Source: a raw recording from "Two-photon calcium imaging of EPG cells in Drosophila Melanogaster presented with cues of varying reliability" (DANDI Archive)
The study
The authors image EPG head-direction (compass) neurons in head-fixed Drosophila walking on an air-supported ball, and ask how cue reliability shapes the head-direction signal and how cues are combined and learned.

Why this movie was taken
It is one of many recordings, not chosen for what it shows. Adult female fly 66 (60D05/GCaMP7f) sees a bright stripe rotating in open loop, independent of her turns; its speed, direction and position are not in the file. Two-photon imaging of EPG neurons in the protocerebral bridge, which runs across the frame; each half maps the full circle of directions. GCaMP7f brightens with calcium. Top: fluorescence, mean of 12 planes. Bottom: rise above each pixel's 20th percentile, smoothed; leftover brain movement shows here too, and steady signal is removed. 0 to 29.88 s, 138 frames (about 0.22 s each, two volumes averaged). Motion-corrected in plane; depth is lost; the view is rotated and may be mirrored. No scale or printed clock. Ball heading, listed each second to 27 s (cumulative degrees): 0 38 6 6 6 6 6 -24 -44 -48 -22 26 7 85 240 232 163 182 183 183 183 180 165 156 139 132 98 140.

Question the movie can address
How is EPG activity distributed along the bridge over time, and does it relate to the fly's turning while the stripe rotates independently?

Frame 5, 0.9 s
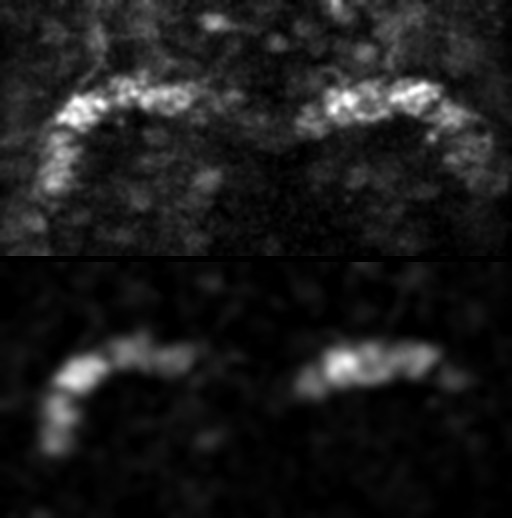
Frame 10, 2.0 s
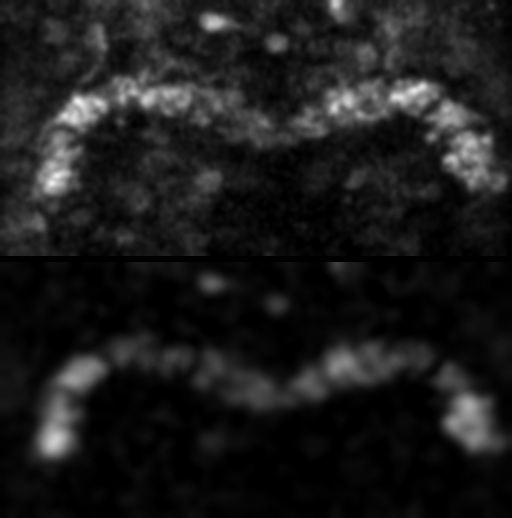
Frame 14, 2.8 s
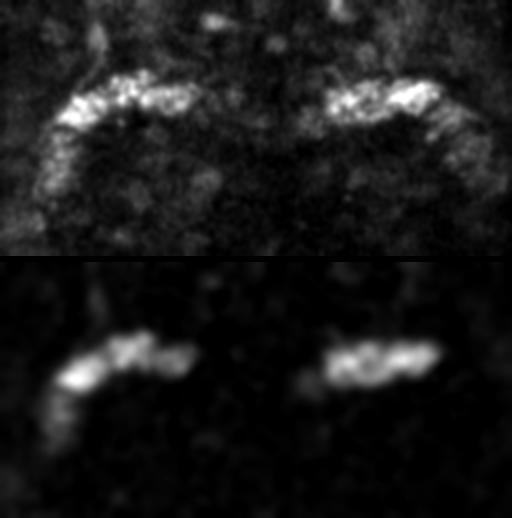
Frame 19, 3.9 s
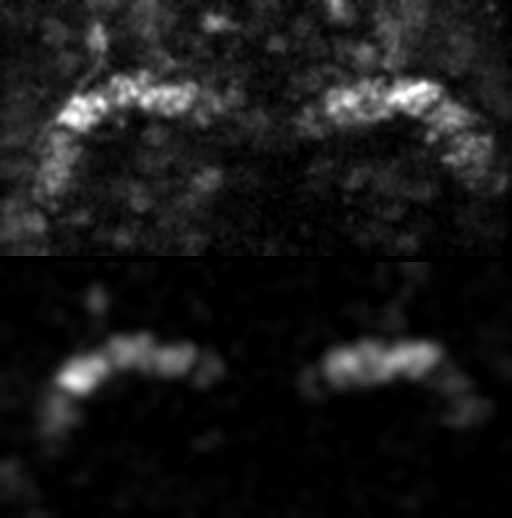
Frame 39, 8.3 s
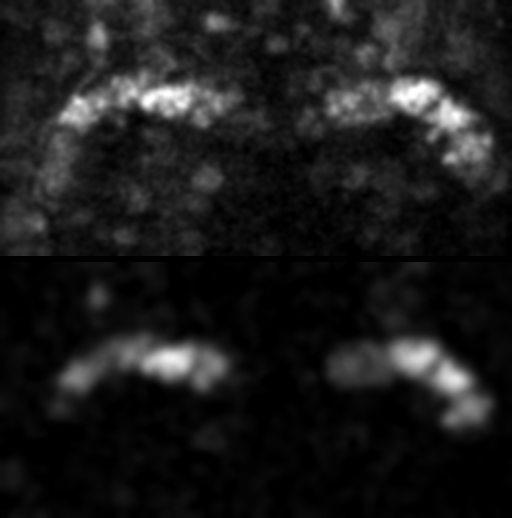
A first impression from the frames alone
A weak second bump appears in both halves while the fly is still. From 3.9 s a separate patch lights in half B's outer arm while that half's main bump is still in the inner and middle glomeruli; it remains at 4.1, 5.0 and 5.9 s. At 5.0 s a faint patch also appears in half A's inner glomeruli, the partner expected if both halves carry the same second direction. The main bump is then at A outer and B inner, so the second peak is several glomeruli away. Sampled heading is flat at 6 degrees. A ring attractor should suppress a distant second peak (established). Inference: the stripe may drive a second position that does not win, with the two cues held side by side for about 2 s. The position resembles the one the bump occupies at 9.4 s. A tail of one broad bump across the map edge is the main alternative.

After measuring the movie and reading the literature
Compass bump broadens, with faint far-side glow
In one episode in one fly standing still on a ball, the compass signal weakened, spread and slid backwards, and for at most three of the ten frames in question (about two-thirds of a second) a faint matching glow appeared on the far side of the compass map in both halves of the brain structure, too weak and brief to show that a second direction was represented.

First, what could not be tested: the stripe's position is not in the file and heading is sampled once a second, so neither a stripe-driven second direction nor a brief turn can be checked directly. The substitute test with an inferred stripe came out null over the clip.

EPG neurons carry one heading as two copies, one in each half of the bridge, and within a half the outer and inner ends are neighbours on the compass. A patch in B's outer arm with a partner in A's inner end is either a second direction or the flank of a bump near the map edge.

The patches are real and bilateral, and in-plane motion and background are clean. Averaging two volumes cannot make a far peak; the plane mean leaves depth motion and midline spill in half A possible. But only 3 of the 10 claimed frames have a matched separate maximum in both halves, and 1-3 of 10 pass the criterion depending on normalisation. Frames 19-21 are a broadening shoulder. In frames 22-24 both halves show about 0.2 against a main peak of about 0.7: above frame noise (joint p = 0.0005, uncorrected), yet within the range of other frames with the bump in the same place. Frames 25-28 are one broad bump over the map edge. AICc prefers one peak in all three windows, though that test is unspecific: it prefers two in ordinary single-bump frames. Cross-half error leans to two peaks in 22-24.

The main bump was moving, back at about 60 then forward at about 78 deg/s, with activity down about 40% from frame 17 to 26.

Did the stripe cause it? Bump position has a 90 deg/s component of constant phase, a published speed, and its line passes near the patch. But p is 0.09 over all published speeds, and stripe side exceeds mirror in both halves in 3 of 8 episodes, is lower in 2 and mixed in 3. A 0.1 bump would nearly escape this test. Movies 70 and 98 give weak leanings both ways. The same fly's other still period shows at most isolated single frames, depending on normalisation, but a 0.2 bump is usually missed by that detector.

I conclude that 7 of 10 frames are flank or tail of one weakened bump, and 3 of 10 hold a faint far-side rise of unknown cause, in one episode in one fly. 'Two cues held side by side for 2 s' is not established. The nearest paper opened, the source PMC12321575, fits one von Mises and drops poor fits; I found no second-bump account in the passages read.

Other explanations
A. Stripe-driven second position that loses to the main bump (first reader), about 0.15. The decisive test, comparison with the recorded stripe position, cannot be run: it is not in the file.
Substitute, with an inferred 90 deg/s stripe: bump position has a +90 deg/s component (0.41; phase -165 and -153 deg in the two halves of the clip), one of seven published speeds, and its line passes near the patch (252-291 deg predicted, 225-250 seen) and meets the bump as it reverses. Stripe side minus mirror side in frames 20-24 is +0.056 and +0.052 (4 frames).
Against: p = 0.09 over all 14 signed published speeds (0.006 if 30 deg/s is left out). Stripe side exceeds mirror in both halves in 3 of 8 episodes, is lower in both in 2 of 8, and mixed in 3 of 8; overall (30 frames) -0.003, rank 0.60, and 0.81 with the window excluded. The 90 deg/s far residual ranks 59 of 89. Power: an injected 0.2 bump gives 0.076, a 0.1 bump 0.028, against a null 99% of 0.031.
In other movies: 70's far residual is strongest at -180 deg/s, near its bump's own speed (R2 only 0.024), and 98 at +60 deg/s ranks 0.07, both leaning to this rival; 98 at -60 (0.40) and 70 at -180 (0.48) in the mirror test do not.

B. Unsampled turn, or self-motion against cue, about 0.12. Heading is flat at 6 deg but known only once a second; not testable.

C. Imaging or processing artefact, about 0.05. Averaging two volumes would smear a 60 deg/s bump by about 13 deg (arithmetic), so it cannot create a far peak. Baseline subtraction can sharpen patch edges in the lower panel, but the traces come from the upper panel. The 12-plane mean loses depth, and light from B's innermost glomerulus could spill into A's at the midline (segments correlate at 0.70); that could feed A7 but not B's outer arm. Depth motion is not excluded.

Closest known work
Nearest: PMC12321575 (source; opened, passages). Same neurons, indicator, bridge imaging and open-loop stripe; wider bumps with weaker cues, and cue conflict. Differs: one-peak fits and group statistics; no second-peak analysis in the text read. Left as new: only an unestablished three-frame far-side rise in one fly.
PMC5440168 (opened, passages): E-PG imaging in the bridge shows one bump on each side, the expected copies of one heading, and says cue jumps can reset the bump (citing Seelig & Jayaraman 2015 and Kim et al. 2017, neither opened). Differs: darkness or closed loop.
PMC5529380 (opened, passages): ring model that keeps only one bump when shown two cues; model only.
PMC5306390 and PMC11349202 (opened; keyword searches gave no match).
PMC9584540 (abstract opening only): multiple bumps in continuous attractor models; theory.

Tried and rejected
PCA-phase fits: uneven spacing, replaced by positional phase; results reported above. AICc as proof of two peaks: rejected, since it also prefers two in single-bump frames. Stripe-locked far residual and stripe-versus-mirror test: null over the clip, weak power for a 0.1 bump. Pull of the bump by an inferred 90 deg/s stripe: fitted in one half, correlation in the other 0.22 and 0.60, but -180 deg/s gives 0.23 and 0.45. First 90 deg/s surrogate (0 of 3000) tested only +/-90; 0.09 over all published speeds is used. Far-half centroid tracking showed no clean travel, contaminated by flanks. rec_15982077 not analysed.

